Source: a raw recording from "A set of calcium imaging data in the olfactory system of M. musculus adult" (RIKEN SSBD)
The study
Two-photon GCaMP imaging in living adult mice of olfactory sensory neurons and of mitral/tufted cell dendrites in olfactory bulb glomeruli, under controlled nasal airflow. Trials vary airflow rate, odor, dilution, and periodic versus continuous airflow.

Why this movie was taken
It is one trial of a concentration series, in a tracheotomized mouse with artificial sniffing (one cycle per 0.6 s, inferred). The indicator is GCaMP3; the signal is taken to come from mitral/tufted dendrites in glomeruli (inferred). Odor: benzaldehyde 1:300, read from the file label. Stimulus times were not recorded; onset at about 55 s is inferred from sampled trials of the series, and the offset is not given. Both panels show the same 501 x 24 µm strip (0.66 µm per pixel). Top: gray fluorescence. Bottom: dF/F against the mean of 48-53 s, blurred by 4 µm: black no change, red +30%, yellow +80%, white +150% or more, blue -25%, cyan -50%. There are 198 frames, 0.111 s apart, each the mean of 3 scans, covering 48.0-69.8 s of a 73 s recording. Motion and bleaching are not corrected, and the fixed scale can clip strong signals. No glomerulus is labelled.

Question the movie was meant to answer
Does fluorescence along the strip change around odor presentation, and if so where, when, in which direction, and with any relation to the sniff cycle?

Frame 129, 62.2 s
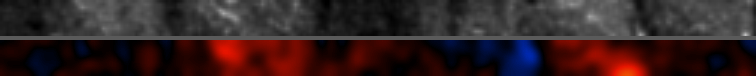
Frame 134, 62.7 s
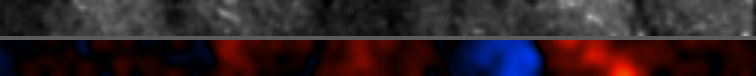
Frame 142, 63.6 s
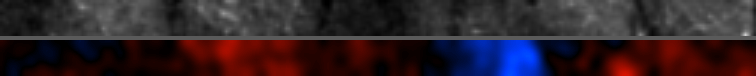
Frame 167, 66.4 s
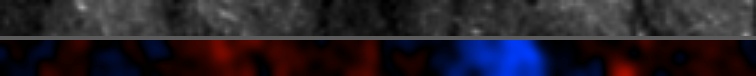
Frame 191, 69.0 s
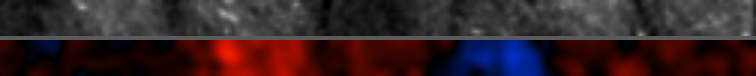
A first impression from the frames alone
Strongest responder goes below its pre-odor calcium for almost 8 s and loses its airflow rhythm while other glomeruli keep pulsing. Seen: after the fall at 61.2-61.8 s, tufts cross baseline at about 61.9 s. The deficit deepens to about -20 to -25% by 64-66 s, then eases to about -3 to -7% at 69.8 s. The 0.6 s swing present before odor nearly disappears, while the domain across the dim region, the dim region and the tissue beyond the patch still make small pulses. Known: GCaMP3 decay alone stops at baseline, and seconds of suppression is long for one afterhyperpolarization. Inference: the odor switched off this glomerulus's airflow-driven input, through adapted receptor neurons, presynaptic inhibition of their terminals or lasting local inhibition. A glomerulus that reports airflow before odor and is blind to it for many sniffs afterwards bears directly on how flow and odor signals share one channel.

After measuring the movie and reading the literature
Strong odor silences a glomerulus's sniff rhythm afterwards
In one trial, after a strong benzaldehyde pulse, one responding spot in a mouse's olfactory bulb nearly lost, for about 7 seconds, the small brightening it had shown with every artificial sniff and sat below its earlier brightness; in one trial with a nine-fold weaker odor the same spot resumed pulsing within about a second.

First, the limits. This is one glomerulus in one trial at 1:300. The decisive tests (repeats, clean-air switches, sensory-terminal imaging, inhibition block) could not be run, and one argument I first offered failed its check.

What is seen: before odor the glomerulus brightens with each artificial sniff, 6.9% in amplitude in its brighter half. Benzaldehyde drives it above +100%. When the response ends, its signal crosses the pre-odor mean at 62.0 s, reaches -18.5% (-24% in the brighter half), and stays below every pre-odor sample until 69.1 s, with recovery incomplete at the end. All 12 of 12 post-odor cycles are smaller than the smallest of 11 before. About 8% of the rhythm remains, slightly above the off-frequency limit and shifted in phase, so 'nearly lost' is right and 'abolished' is not.

Airflow continued: 3 of 5 other rhythmic regions kept their pulse. The other 2, weak to begin with, lost theirs, so the loss is not unique to this glomerulus. Movement, bleaching, clipping and repeated frames do not explain the result, averaging of three scans cannot, and the unblurred panel shows the same dimming.

After 1:2700 the long silence is absent, 0 of 1: the same glomerulus dips for about a second and resumes at 6.5%. This fits dependence on odor strength but one trial per concentration does not establish it.

Why below baseline? The pre-odor mean was partly sustained by sniff-driven activity, and the deficit follows the lost rhythm across pixels, even with odor response partialled out (0.95 inside the patch), although shared background contributes and in one sub-region odor response predicts it equally well. I had also matched the slope to the indicator's decay by assuming brief pulses. The rhythm is almost sinusoidal (second harmonic 0.07 of the first, against 0.42 predicted), so that match is withdrawn. A smooth drive predicts 14-49% depending on decay; the observed 22% lies inside. Loss of drive can account for the size, but an additional active drop is not excluded.

Cause is untested. Reduced receptor-neuron input is a leading guess, since suppressed M/T calcium often accompanies reduced glutamate and long-odor habituation was traced to the periphery; a recent study argues that sensory inhibition is unlikely to be the sole cause of post-odor suppression.

The nearest paper I opened, PMC13066794, already reports post-odor suppression of strong responders in mouse M/T glomeruli. What remains is near loss of the clean-air rhythm in this one case. The probable source paper could not be read and may plot it.

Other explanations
(1) Lasting intraglomerular or presynaptic inhibition, about 0.22: FOR local, after the strongest sustained response; AGAINST nothing decisive, only its long duration.
(2) M/T afterhyperpolarization, about 0.12: FOR follows the largest activation; AGAINST about 7 s is long; a subthreshold rhythm would be invisible to calcium, so it is not excluded.
(3) Lateral inhibition from neighbours, about 0.06: FOR G2 and the dim region stay +5 to +10% after odor; AGAINST adjacent G4 is not below baseline, though its rhythm cannot be tested.
(4) Airflow stopped or weakened, about 0.03: AGAINST dim region, G2 and G5 keep the rhythm; FOR the weak far-left and G1 rhythms also fall.
(5) Bleaching, focus shift, saturation or display, about 0.02: AGAINST partial recovery by 69 s, shifts of 0.1 native pixel or less, gray panel agreement. A purely axial focus change limited to G3 was not measured, but would not remove a rhythm elsewhere preserved.
(6) Hemodynamic or pH contribution to the slow level: not testable here without a calcium-independent channel; it would not explain the loss of rhythm.

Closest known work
NEAREST OPENED: PMC13066794 (opened in passages; iScience 2026). Same: mouse M/T glomerular calcium imaging, 5 s odors, ON-responding glomeruli suppressed after odor, lasting seconds or longer. Differs: population analysis with GCaMP6f; a passage search for 'sniff' and 'airflow' found nothing. It argues that sensory-neuron inhibition is unlikely to be the sole cause. LEFT AS NEW: in one glomerulus, near loss of the clean-air sniff rhythm during that suppression, absent in one weaker-odor trial.
PMC4585128 (opened in passages): 30 s odor reduces later glomerular odor responses for minutes, attributed to peripheral adaptation; it tests odor responses rather than the clean-air rhythm.
PMC8059884 (opened in passages): overtly suppressed M/T calcium often accompanies reduced glutamate input; supports, does not prove, an input cause here.
PMC7378796 (opened in passages): sniff-locking of OSN and M/T signals; post-odor loss not seen in the passages read.
PMC5719977 (opened in passages): history-dependent mitral responses, Thy1-GCaMP3. PMC3610170 (opened in passages): sniff-linked M/T calcium; no undershoot in those passages. PMC5517565 (opened): no match for undershoot terms. Patterson et al. 2013 odor afterimage: cited in PMC13066794, not opened.

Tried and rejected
WITHDRAWN: the quantitative decay-time match (second harmonic test failed); 'residue within noise' (a residue of about 8% exceeds the off-frequency limit in G3); selectivity for one glomerulus (2 of 5 other rhythmic regions also lost a weak rhythm).
REJECTED: movement, repeated frames, bleaching and clipping as causes.
NOT USED: gray-panel dF/F magnitudes (about -43% in G3R), because display offset inflates them.
TESTS THE CLAIM NEEDS THAT COULD NOT BE RUN: repeats of 1:300; clean-air switch; the rest of the dilution series; sensory-terminal imaging; GABA block; calcium-independent channel; signal before 48 s and after 69.8 s.
PROJECTION, AVERAGING, EXCERPT: 3-scan averaging lowers a 1.67 Hz rhythm by only about 6% at all times, so it cannot create the loss. The 4 µm blur mixes edges but the loss is also inside the patch and the dimming is in the unblurred panel. The 5 s baseline defines 'below', and the excerpt censors recovery; an unusually high baseline cannot be excluded from this excerpt, but the same pre-odor rhythm is present in the other trial.

